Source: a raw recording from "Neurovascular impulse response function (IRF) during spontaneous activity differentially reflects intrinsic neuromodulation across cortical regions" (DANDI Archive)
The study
The authors use widefield imaging of dorsal cortex in awake, head-fixed mice to ask whether the coupling between spontaneous neuronal activity and haemodynamics depends on neuromodulators. Pupil, whisking and body movement track arousal.

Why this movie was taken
It is one of many resting-state recordings, not chosen for what it shows, and may be uneventful. Female Thy1-jRGECO1a mouse with GRAB-ACh; windows over both hemispheres, anterior up (possibly rotated or mirrored). Left: population neuronal calcium (jRGECO1a). Middle: acetylcholine (GRAB-ACh). Right: total haemoglobin from reflected light; dilating vessels brighten. All show the same field; black is outside the exposed cortex. Grey level is change from each pixel's clip median, so brighter is more, and steady differences between places are removed. Fluorescence was corrected for haemoglobin absorption, but vessel artefacts can remain; motion and bleaching were not corrected. Single cells are not resolved. 0-54 s, 181 frames, 0.3 s apart; in the middle and right panels every second frame is interpolated. Scale not recorded. No stimulus. Pupil was mostly 15-23% of eye diameter (recording median 24), with 22-27% at 32-38 s; body movement was highest at 32-38 s, with smaller peaks at 12-14 and 20-22 s.

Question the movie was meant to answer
How do spontaneous calcium, acetylcholine and blood volume vary over the cortex, and how do they relate to each other and to arousal?

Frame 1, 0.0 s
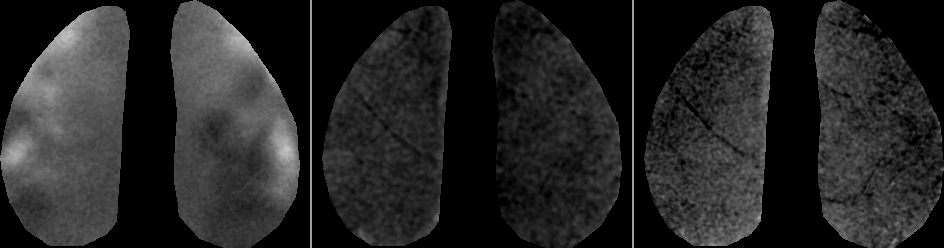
The dorsal cortex of this awake mouse is in a quiet state with local activity: pyramidal populations are active in patches, while acetylcholine is low almost everywhere. jRGECO1a, driven by Thy1, reports pooled calcium mainly from excitatory neurons, including their dendrites and axons. GRAB-ACh senses extracellular acetylcholine, released in cortex largely by basal forebrain axons that become more active with arousal. Total haemoglobin follows blood volume; in other work, active neurons, with interneurons and astrocytes, relax arteriolar muscle, so blood volume rises about a second later. Acetylcholine could alter that coupling by changing neuronal firing or acting on vessels, and this recording can show only how the three covary.

Calcium is high at the lateral margin of both hemispheres, probably lateral somatosensory or neighbouring auditory cortex, and in smaller anterolateral patches. The rough mirror symmetry suggests homotopic areas co-activating through callosal or shared thalamic input. Neighbouring patches lie below their usual level, so excitation is not global. The dim, nearly uniform acetylcholine signal fits low arousal, though uncorrected bleaching or drift could shift it. Haemoglobin shows no matching lateral rise, perhaps because the vascular response lags; the oblique vessel dark in both it and GRAB-ACh probably leaves a residual absorption artefact in the latter.

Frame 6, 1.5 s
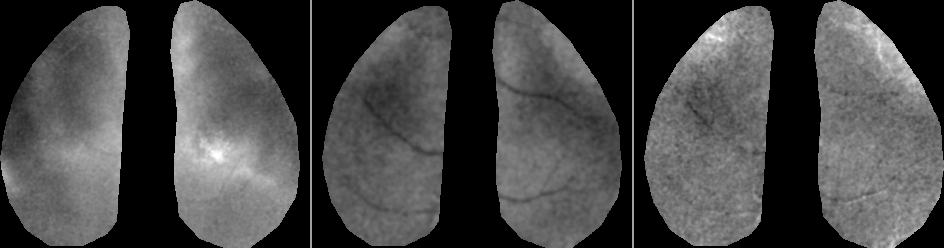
Excitatory activity is moving between cortical networks within fractions of a second, while acetylcholine climbs more slowly and broadly. Posterior, probably visual, populations fire together in both hemispheres at 0.3 s as anterior activity falls. By 0.6 s calcium peaks in a compact central patch, probably somatosensory or parietal, with a weaker partner across the midline; anterolateral areas burst strongly on both sides at 0.9 s. The central patch is active again by 1.5 s, with a lateral band. Bilateral pairing supports callosal or shared thalamic drive, while the unequal strengths suggest added local recruitment.

GRAB-ACh rises from about 0.9 s, most clearly posteriorly at first, probably from basal forebrain release, although no movement peak is reported here and residual haemoglobin signal could contribute.

Blood volume increases along the anterolateral margins, including branching vessels, consistent with arteriolar dilation. A slight rise has begun by 0.6 s, but most of it comes after the 0.9 s anterolateral burst, so it probably starts to answer that burst on top of a broad rise. The central patch has no comparable focal blood response yet.

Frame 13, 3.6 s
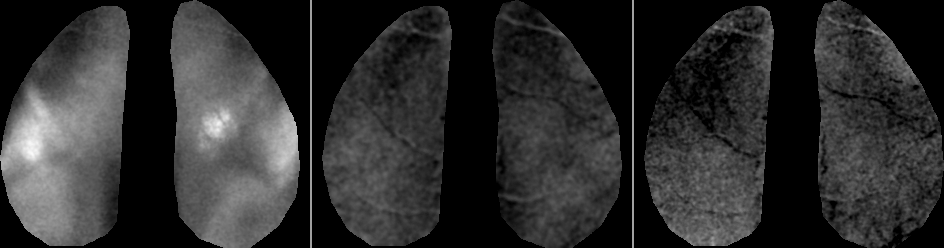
Excitatory activity keeps hopping between local networks, while blood volume and acetylcholine complete a slower rise and fall. After the central burst, calcium rises anterolaterally in both hemispheres at 1.8 s, then quietens. At 3.0 s a neighbouring central population, slightly anterior to the one active at 1.5 s, fires without an obvious matching partner. It falls silent at 3.3 s as lateral cortex in that hemisphere fires, then returns at 3.6 s with strong lateral activity on both sides. This alternation suggests separately recruited sensory networks.

Blood volume peaks near 2.4 s. On top of a cortex-wide rise, one hemisphere's anterolateral vessels and tissue fill strongly, about a second after that region's 0.9 s burst, which fits a lagged arteriolar response; the equally recruited opposite side responds little, and there is no clear focus beneath the central patch.

GRAB-ACh peaks at 1.8 s, now strongest anteromedially, and is falling by 2.4 s while blood volume still rises, so cholinergic release probably contributes and then wanes. Shared bright anterior vessels show that the signal still carries vascular or motion artefact.

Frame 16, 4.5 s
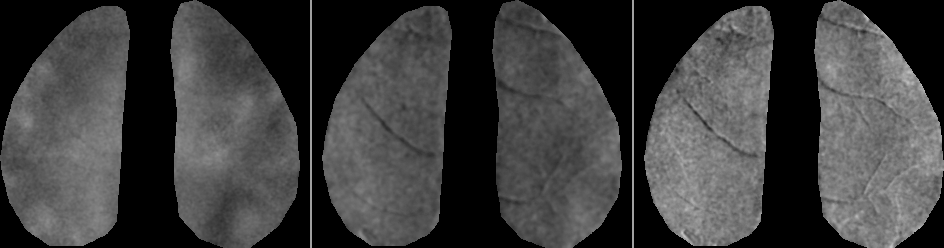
Excitatory populations finish their sequence of local bursts and fall briefly quiet together, while blood volume begins a second broad rise. The central population keeps firing at 3.9 s as both lateral margins fall silent; by 4.2 s it has switched off and the lateral margins and posterolateral cortex are active in both hemispheres. By 4.5 s calcium is low and nearly even. This repeats the earlier alternation, though the co-activation at 3.6 s shows the two networks are not strictly exclusive. Such fast collapse suggests brief synchronous bursts, probably ended by local inhibition or loss of thalamic input.

Blood volume rises across both hemispheres by 4.5 s, including previously low anterior cortex and branching posterior vessels. It follows the 3.3-3.6 s lateral activity by about a second, consistent with arteriolar dilation, but its breadth and lack of a focus under the central patch suggest pooled or systemic drive. GRAB-ACh climbs only slightly, and shares those vessels, so cholinergic release remains uncertain.

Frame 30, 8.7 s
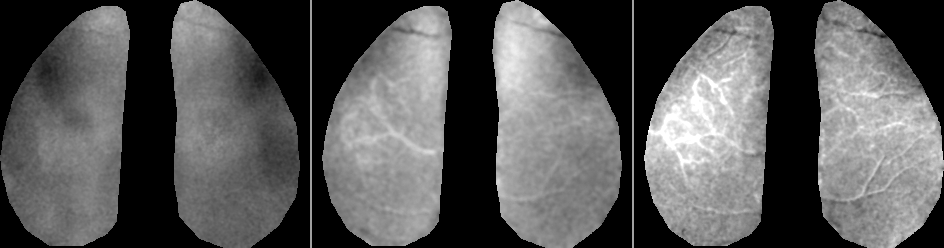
A sustained burst of excitation, led by one hemisphere and ending as one of the recording's largest bilateral discharges, now produces a strong focal blood response. After blood volume peaks broadly near 4.8 s and falls, posterolateral and central populations become active in both hemispheres by 6.0 s. At 6.3 s central and lateral cortex fire on both sides; from 6.6 to 7.5 s one hemisphere's central, then lateral, cortex keeps firing, well above its partner, while posterior cortex there is silent. At 7.8 s both central populations discharge together, about equally, with lateral cortex; by 8.1 s activity has moved to lateral and posterior cortex on both sides, and it has collapsed by 8.7 s. This order suggests propagation or sequential recruitment.

Blood volume begins to rise locally over the leading hemisphere by 7.2-7.8 s, and by 8.4 s branching vessels and tissue there are bright, about 1.5-2 s after firing built up, consistent with arteriolar dilation. The opposite side responds only weakly so far, despite an equal 7.8 s burst, so the vessels probably integrate firing over a second or more.

GRAB-ACh rises over the leading region by 7.2 s, so local release or activity-linked signal is possible. A larger rise across cortex, strongest anteromedially, follows from 8.4 s and more likely reflects acetylcholine; its bright vessels are probably artefact.

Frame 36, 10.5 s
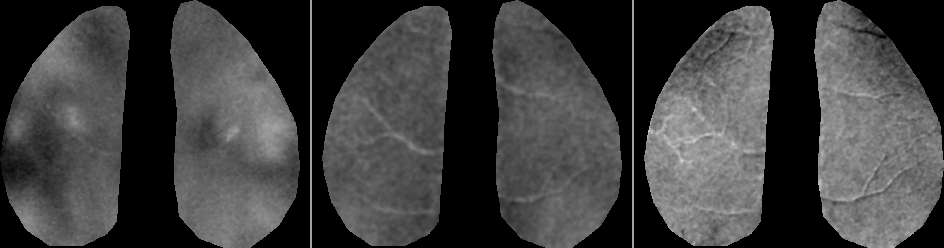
Acetylcholine surges across the whole cortex, most in frontal areas, and falls within about a second, without any reported movement peak. At 9.0 s GRAB-ACh is about 6% up anteromedially, probably over secondary motor cortex, and 2.5-4% elsewhere; it halves by 9.6 s and is back near its usual level by 10.2 s. Anterior calcium is only modestly raised and frontal blood volume rises less than elsewhere, favouring release from basal forebrain axons. In other work brief facial twitches accompany phasic cortical acetylcholine (PMC13251989), and such a twitch would not stand out here. The rapid fall leaves motion artefact possible.

At 9.0 s the central population of the other hemisphere fires, well above its partner, and has faded by 9.3 s. After a widespread lull, central foci and lateral bands co-activate bilaterally at 10.5 s beside silent cortex, so the balance between hemispheres varies from burst to burst.

The focal blood response over the side that fired longest persists beyond 9.6 s, as blood volume peaks across cortex, and has largely drained by 10.5 s, leaving a lateral remnant, consistent with arteriolar recoil. The opposite central cortex now fills weakly, probably answering the 7.8 s burst.

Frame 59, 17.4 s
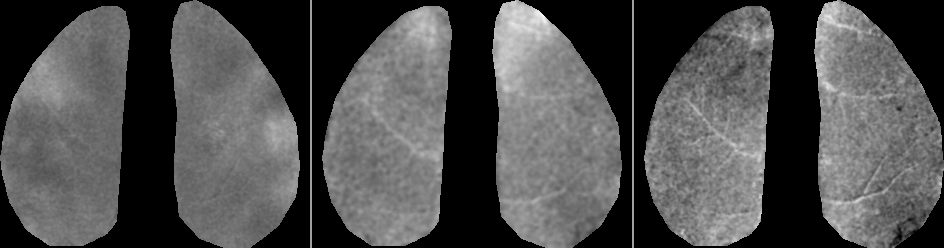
Acetylcholine now builds in frontal cortex over seconds while excitatory activity there stays nearly flat. GRAB-ACh first makes a small rise near 12.6 s, frontally strongest, during the 12-14 s movement peak. It drops to a low at 14.4 s, then climbs anteromedially in both hemispheres from 15.0 s; by 17.4 s it is strong in one and weaker in the other. Basal forebrain release therefore probably has a part tied to movement and a slower part that outlasts it. Frontal blood volume swings both ways during the climb, so blood alone does not explain it.

Calcium falls widely by 11.7-12.0 s, rises centrally at 12.3 s, recruits anterolateral then lateral cortex at 12.9-13.8 s, and drops almost everywhere at 14.1-14.4 s, probably a shared down phase. A central population fires hard on the rebound at 14.7 s; by 17.4 s calcium is nearly even apart from weak lateral patches.

Blood volume peaks near 12.0 s, about 1.5 s after the 10.5 s co-activation, and drains by 13.8 s. At 16.8 s it drops abruptly, most along the midline of one hemisphere, and recovers by 17.4 s. Venous emptying or brain motion could cause this; paired bright and dark vessel edges show displacement, so vessel brightening alone is weak evidence of dilation.

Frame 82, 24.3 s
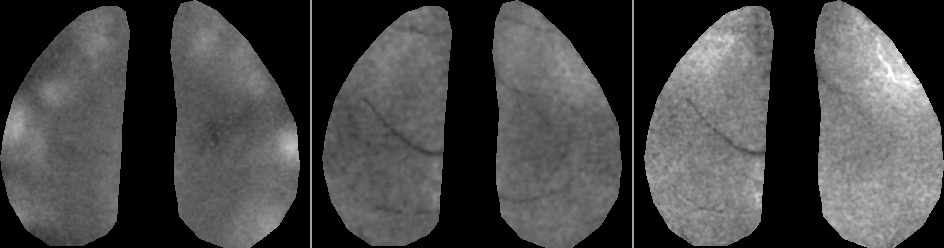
A paired burst of excitation gives another clear neurovascular response, in anterolateral cortex, starting from low acetylcholine. Calcium moves among lateral and central patches from 18.6 to 22.2 s. By 23.1 s anterolateral and posterior populations are active in both hemispheres while lateral cortex between them falls silent, probably through shared thalamic or callosal drive with inhibition or withdrawn input between; anterolateral firing peaks at 23.4 s. The surge has collapsed by 24.0 s, leaving small lateral foci at 24.3 s.

Blood volume is low everywhere at 23.1 s, then rises anterolaterally on both sides by 24.0 s, much more on the side whose calcium had been high since 22.2 s. The brain shifts one way at 24.0 s and the other by 24.6 s, but the anterolateral branching vessel stays bright through both shifts, so it is probably a dilating arteriole. Posterior cortex shows no comparable focus, so coupling differs between regions or lags.

The frontal lead in GRAB-ACh is gone by 18.6 s, though its level stays raised as the pupil reaches 23% at 18-20 s. A weak rise peaks at 21.6 s during the reported movement peak, alongside blood volume, and reverses by 23.1 s. GRAB-ACh recovers frontally only with the filling itself, so high acetylcholine beforehand evidently isn't required.

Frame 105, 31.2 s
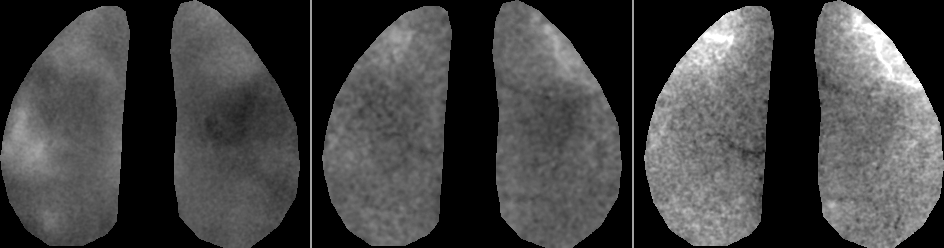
Excitatory cortex produces large, alternating bursts while acetylcholine is low, and anterolateral vessels fill after their own cortex has fired repeatedly. After a lull at 26.7 s, calcium surges at 27.6 s along lateral and anterolateral cortex, much more strongly in one hemisphere. By 28.8 s that lateral population is well below its usual level. At 29.1 s anterolateral populations burst in both hemispheres while lateral cortex is silent, and they fire again at 29.7 and 30.3 s, with one side still active at 30.9 s. Inhibition or a hyperpolarised "down" phase could explain the reversals; in other work, low cholinergic tone favours such synchrony.

GRAB-ACh falls by 26.7 s and stays lowest anteromedially to 28.8 s, consistent with reduced basal forebrain release. Its anterolateral recovery at 31.2 s follows the blood-filled vessels, so is partly suspect.

Blood volume drains by 25.5 s, rises modestly and broadly at 28.8-29.4 s, then concentrates anterolaterally from 30.6 s, strongest by 31.2 s and more on the side that fired longer. This is 1-2 s after the repeated anterolateral bursts, as expected for local arteriolar dilation. The brief 27.6 s lateral burst leaves at most a weak local rise, perhaps because it lasted only one frame.

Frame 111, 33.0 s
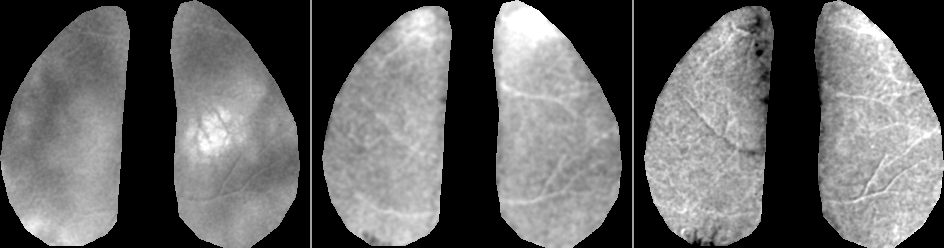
The cortex switches into an aroused, moving state: excitatory neurons in central cortex fire strongly as acetylcholine climbs, first in frontal cortex. Calcium is low centrally until 31.8 s, then surges at 32.1 s in both hemispheres, more in one, with a separate small lateral focus there. It dips at 32.4 s but persists to 33.0 s, with posterior cortex also active, while frontal calcium rises only briefly and modestly. This coincides with the start of the reported movement and pupil dilation, so the patch is probably limb somatosensory or motor cortex driven by motor commands and sensory feedback. Dark vessels crossing it show the signal comes from tissue beneath them.

GRAB-ACh is high frontally by 32.4 s, when the rest of cortex is only slightly up, and raised everywhere by 33.0 s. Frontal calcium and blood volume show no comparable rise, favouring basal forebrain release. It is sampled too coarsely to order its onset firmly against the 32.1 s burst.

Anterolateral blood volume fades as cortex-wide volume rises; over the stronger central burst it is only slightly above the rest by 33.0 s. Paired vessel edges, strongest at 32.4 s, indicate brain displacement, so vessel brightening isn't reliable evidence of dilation here.

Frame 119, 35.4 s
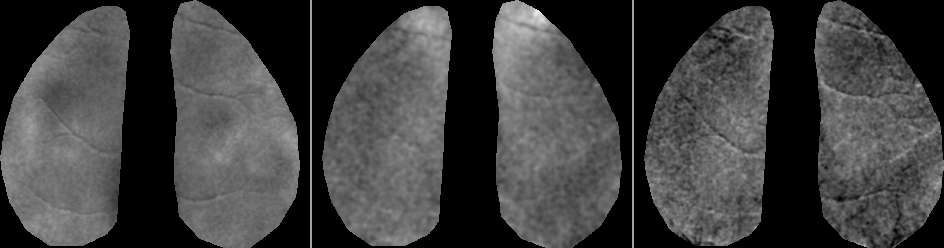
The moving mouse's central cortex fires in repeated bursts rather than staying active, and blood volume surges, then collapses while acetylcholine stays high. Central calcium nearly vanishes at 33.3 s, peaks very strongly at 33.6 s, fades by 34.5 s, peaks again at 34.8 s with a weaker opposite partner, and is gone by 35.4 s. Bursts about a second apart suggest recurring motor or sensory drive ended by inhibition.

Blood volume peaks across both hemispheres near 34.2 s, then falls by about 2 uM to below its usual level by 34.8 s, just as the second burst occurs. So fast and general a loss suggests arousal-linked constriction or a pressure change, such as straining, though displacement may contribute. Tissue over the stronger burst and lateral branching vessels stay comparatively filled, as expected if local arteriolar dilation outlasts a systemic change.

GRAB-ACh is raised over the whole cortex from 33.0 s and remains so at 34.8 s, after blood volume has collapsed; it falls only by 35.4 s, leaving a weaker frontal elevation. Blood signal therefore can't explain the plateau, which is good evidence for sustained cholinergic release during movement and pupil dilation.

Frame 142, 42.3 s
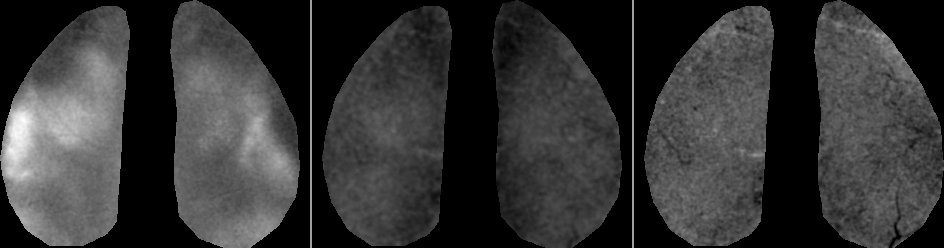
Acetylcholine returns in two smaller frontal pulses before the cortex settles into a low-acetylcholine state with large, alternating bursts. Calcium drops steeply at 35.7 s, most in posterior cortex, probably a shared down phase. Frontal GRAB-ACh is near its usual level at 36.6 s, then rises anteromedially again at 37.2 s, within the period of highest movement, and at 38.4 s. At 37.2 s a central population fires hard with a weaker partner as blood volume drops briefly across the cortex. As at 34.8 s, burst, drop and raised frontal GRAB-ACh coincide, suggesting a discrete movement; blood is low there, so it can't explain the GRAB-ACh rise. By 42.3 s GRAB-ACh is low, especially frontally.

At 39.9 s lateral and posterior cortex fire in one hemisphere, and at 40.2 s both central populations. At 41.7 s anterolateral populations burst together on both sides while lateral cortex is silent; by 42.3 s one hemisphere's lateral and central cortex surge. Lost cholinergic desynchronisation could explain these bursts, though not which hemisphere leads.

Blood volume is raised at 36.6 s, low at 37.2 s, partly refilled at 38.4 s, lowest by 40.2 s and high again at 41.4 s. That last rise could answer the 39.9-40.2 s activity, but its spread suggests systemic drive. GRAB-ACh's small rise at 41.4 s shares its bright vessel, so is suspect.

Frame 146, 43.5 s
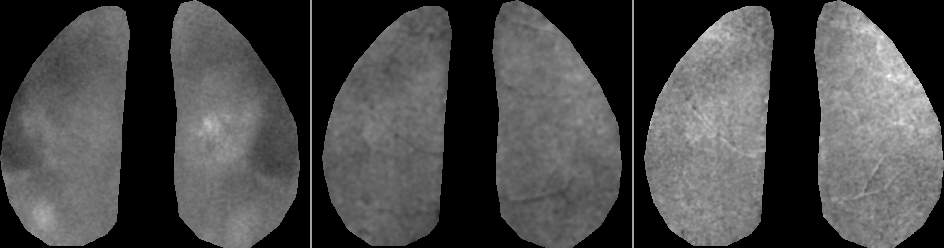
Excitation passes from lateral cortex into central networks on both sides, then fades within about a second as blood volume refills. After the lateral surge at 42.3 s, calcium peaks at 42.6 s in a compact central population of the hemisphere that had been weaker, with a smaller partner opposite. Both persist to 42.9 s, with lateral bands alongside, and fade by 43.2 s. By 43.5 s the lateral margins are below their usual level and only weak central and posterior foci remain. This fits sequential recruitment through shared thalamic or callosal input, with inhibition or a down phase probably ending it.

Blood volume is lowest at 42.6 s and rises broadly by 43.5 s, most along one hemisphere's anterolateral vessels. Anterolateral cortex there had burst at 41.7 s and fired again more weakly at 42.6-42.9 s, so this filling has a plausible local source 1-2 s earlier, on top of a systemic rise. No clear focus lies under the stronger central burst.

GRAB-ACh rises broadly alongside, without frontal lead or reported movement. Vessels look dark in it where blood volume is bright, indicating residual absorption; that alone would lower the signal, so modest acetylcholine release is possible.

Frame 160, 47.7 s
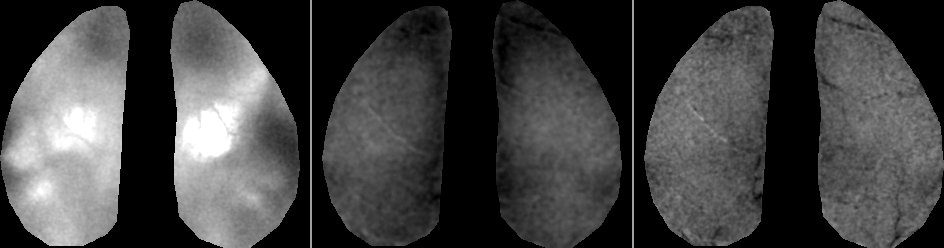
Excitatory populations go from near-silence to one of the recording's strongest bursts, at low acetylcholine and with the pupil at its smallest (15%). Calcium falls deeply almost everywhere at 44.1 s, probably a shared down phase. Anterolateral foci fire at 44.7-45.0 s beside still-silent cortex, and at 45.3 s lateral, central and frontal populations rebound together on both sides. Another low at 46.2 s spares only lateral cortex. Both central populations then surge at 47.1 s and again at 47.7 s, nearly equally, while frontal cortex and one lateral margin stay low. The same central region fires here without reported movement, so the activity at 32-35 s need not have been movement-specific.

GRAB-ACh rises anteromedially in both hemispheres at 45.6 s and is gone by 46.2 s, like a smaller version of the 9.0 s event. It follows the strongest frontal calcium rise of the recording by 0.3 s while blood volume is low, so release is plausible, but activity-linked signal can't be excluded. Frontal GRAB-ACh then falls steadily into the burst.

Blood volume peaks near 43.8 s, most anterolaterally on one side, about two seconds after the 41.7 s anterolateral burst. It drains by 45.6 s and partly recovers. No focus lies under the new burst yet, as expected this early.

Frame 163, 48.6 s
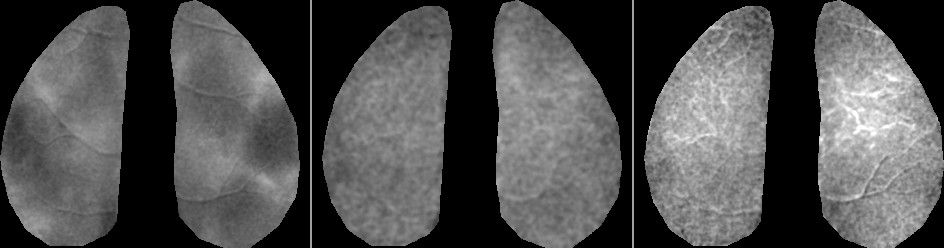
A very strong, nearly symmetric central burst now ends abruptly and is followed by a focal blood response lying directly over it. Central calcium is maximal at 47.7-48.0 s, as lateral cortex on both sides joins and anterolateral and posteromedial cortex falls, suggesting recruitment across somatosensory areas with inhibition or withdrawn input around them. By 48.3 s only a weak residue remains on one side. By 48.6 s that too is almost gone and both lateral margins are low, probably from synaptic inhibition or a down phase.

Blood volume is lowest at 48.0 s, then rises, most over and just anterior to one central burst and about half as much opposite, by 48.6 s, about 1.5 s after onset. Branching vessels and surrounding tissue brighten together, favouring arteriolar dilation; paired edges posteriorly still indicate displacement. Because the bursts were almost equal, the unequal filling points to differences in vessel reactivity, firing duration or what the signal samples.

GRAB-ACh stays relatively high over the central burst while frontal signal is at its low, then recovers with blood volume toward uniformity, a little higher centrally. That central excess could be activity-linked or residual vascular signal, so acetylcholine release is uncertain; a frontal cholinergic surge evidently did not precede this response.

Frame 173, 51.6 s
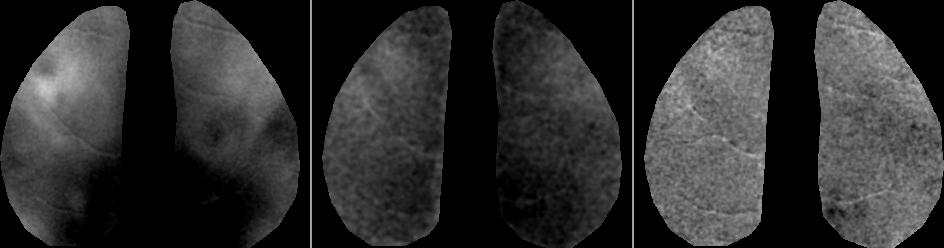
Central neurons are now suppressed after their burst while blood volume above them is still high, so the vascular response outlasts its trigger. At 49.2 s calcium is low over both central regions as blood volume peaks, with branching vessels still prominent over the stronger response. This fits a down phase beneath slowly relaxing arterioles, though residual absorption could deepen the dip. Blood volume weakens by 49.8 s and has collapsed everywhere by 50.4 s, too broadly for local recoil alone.

Lateral and anterolateral cortex fires bilaterally at 49.5 s as posterior cortex falls silent. By 50.7-51.0 s one anterolateral side is suppressed while the other stays active; at 51.6 s the suppressed side rebounds and posteromedial, probably visual and retrosplenial, cortex is profoundly low on both sides. Anterolateral blood volume is so far only slightly above the rest of the cortex.

GRAB-ACh's vessel-marked rise follows blood and is suspect. Its fall by 51.6 s, while blood volume drops only a little, could reflect less acetylcholine release, but its posterior low partly mirrors calcium, so activity-linked or shared optical signal may contribute.

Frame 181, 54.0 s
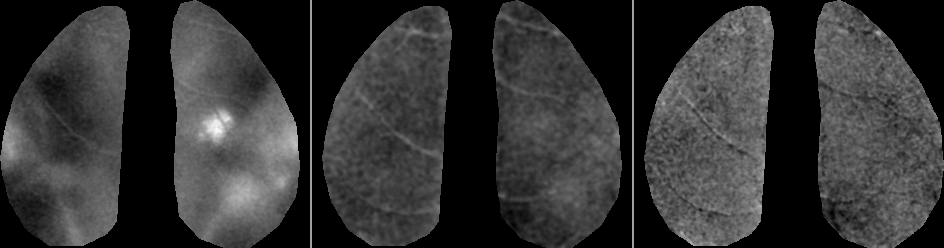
Excitation flips from anterior to posterior cortex, and blood volume shows the same division about a second later. At 51.9 s anterolateral and lateral populations surge in both hemispheres while posterior cortex stays deeply low; by 52.5 s posterior and central cortex have rebounded and anterolateral cortex is low. Calcium is nearly even by 53.1 s. Posterior cortex rises at 53.7 s, more in one hemisphere, then at 54.0 s a compact central population fires strongly while the opposite central cortex is below its usual level, so interhemispheric recruitment there is gated rather than automatic.

Blood volume rises anterolaterally by 52.2-52.8 s as posterior vessels darken, consistent with dilation over cortex that has just fired and less filling where neurons were quiet. Filling is greater in the hemisphere whose anterolateral cortex had also been active at 51.0 s. Blood volume has drained by 54.0 s, too early to answer the last burst.

GRAB-ACh rises most frontally at 52.8 s, where blood volume is also raised, and evens out by 53.4 s, so modest acetylcholine release is possible but not separable from blood signal. By 54.0 s its vessels are bright where blood is dark, indicating residual absorption.

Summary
In this awake cortex, excitatory populations burst in shifting local networks, while blood volume and acetylcholine mostly change over broader areas and longer times. From 0 to 5 s, lateral, central and posterior populations alternated within fractions of a second, often in both hemispheres, probably through callosal or shared thalamic input. A burst led by one hemisphere from 6.3 s, ending in a large bilateral central discharge at 7.8 s, was followed by focal filling at 8.4-9.6 s on the side that fired longest, consistent with arteriolar dilation. GRAB-ACh surged across cortex, most frontally, at 9.0 s and built frontally again by 17.4 s. Anterolateral bursts at 22-23.4 s and 29.1-30.9 s preceded anterolateral filling at 24.0 and 31.2 s. During movement and pupil dilation, central cortex fired repeatedly from 32.1 to 34.8 s and acetylcholine rose everywhere, frontally first; blood volume peaked near 34.2 s and collapsed by 34.8 s, before GRAB-ACh fell. Frontal pulses returned at 37.2 and 38.4 s. Acetylcholine was low by 42.3 s as large bursts returned. A nearly symmetric central burst at 47.1-48.0 s, with the pupil smallest, preceded focal filling at 48.6-49.2 s. By 54.0 s one central population fired alone while blood volume had drained.

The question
The movie answers this partly. Calcium varies fastest and most locally. Blood volume combines broad swings with focal responses: above central cortex it follows calcium by about 1.2 s (correlation near 0.5), and one hemisphere's anterolateral filling follows most of its own bursts by 1-2 s. Brief bursts leave little focus (9.0, 27.6 s), so coupling is variable. Frontal GRAB-ACh fits arousal best: across 2 s averages it correlates with movement (0.66) and pupil (0.59), blood volume only weakly (0.2-0.3), though one episode dominates. GRAB-ACh and blood volume also covary without lag (0.69), so many small shared rises are suspect; at 34.8 and 37.2 s they separate. Focal responses began from low acetylcholine, so a preceding surge isn't required. Whether acetylcholine changes coupling remains unanswered: there is one main arousal episode, and displacement, residual absorption and coarse sampling affect the signals. With so small a pupil, drowsiness can't be excluded; in other work head-fixed mice often fell asleep during imaging and blood volume then swung more (PMC7758068).

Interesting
1. One hemisphere's central population sometimes fires far above its partner (3.0, 54.0 s), yet the pair is more strongly correlated (0.79) than the lateral pair (0.50), and its largest bursts are nearly equal (7.8, 47.7 s). Weak drive may recruit one side and strong drive both. I am fairly sure of the pattern, unsure of the cause. Map areas with sensory stimulation, grade the drive, and silence callosal axons.

2. Vessels seem to answer sustained rather than brief firing. Central cortex burst equally on both sides at 7.8 s, but only the side active since 6.3 s filled strongly; repeated anterolateral bursts preceded filling, whereas the one-frame lateral burst at 27.6 s left at most a weak rise. Filling is also unequal between hemispheres for similar firing (0.9, 47.7 s). Confidence is moderate. Image arteriole diameter by two-photon microscopy while varying optogenetic burst duration.

3. GRAB-ACh pulses strongest in frontal cortex appear at 9.0, 37.2, 38.4 and 45.6 s, some without a reported movement peak, though brief twitches could be missed. Frontal basal forebrain axons may fire in short, separate episodes. Confidence is low to moderate: the same frontal, one-sided pattern in another recording of this mouse could reflect uneven sensor expression, and the 45.6 s pulse follows frontal calcium. Image those axons' calcium, with a non-binding GRAB mutant as control.

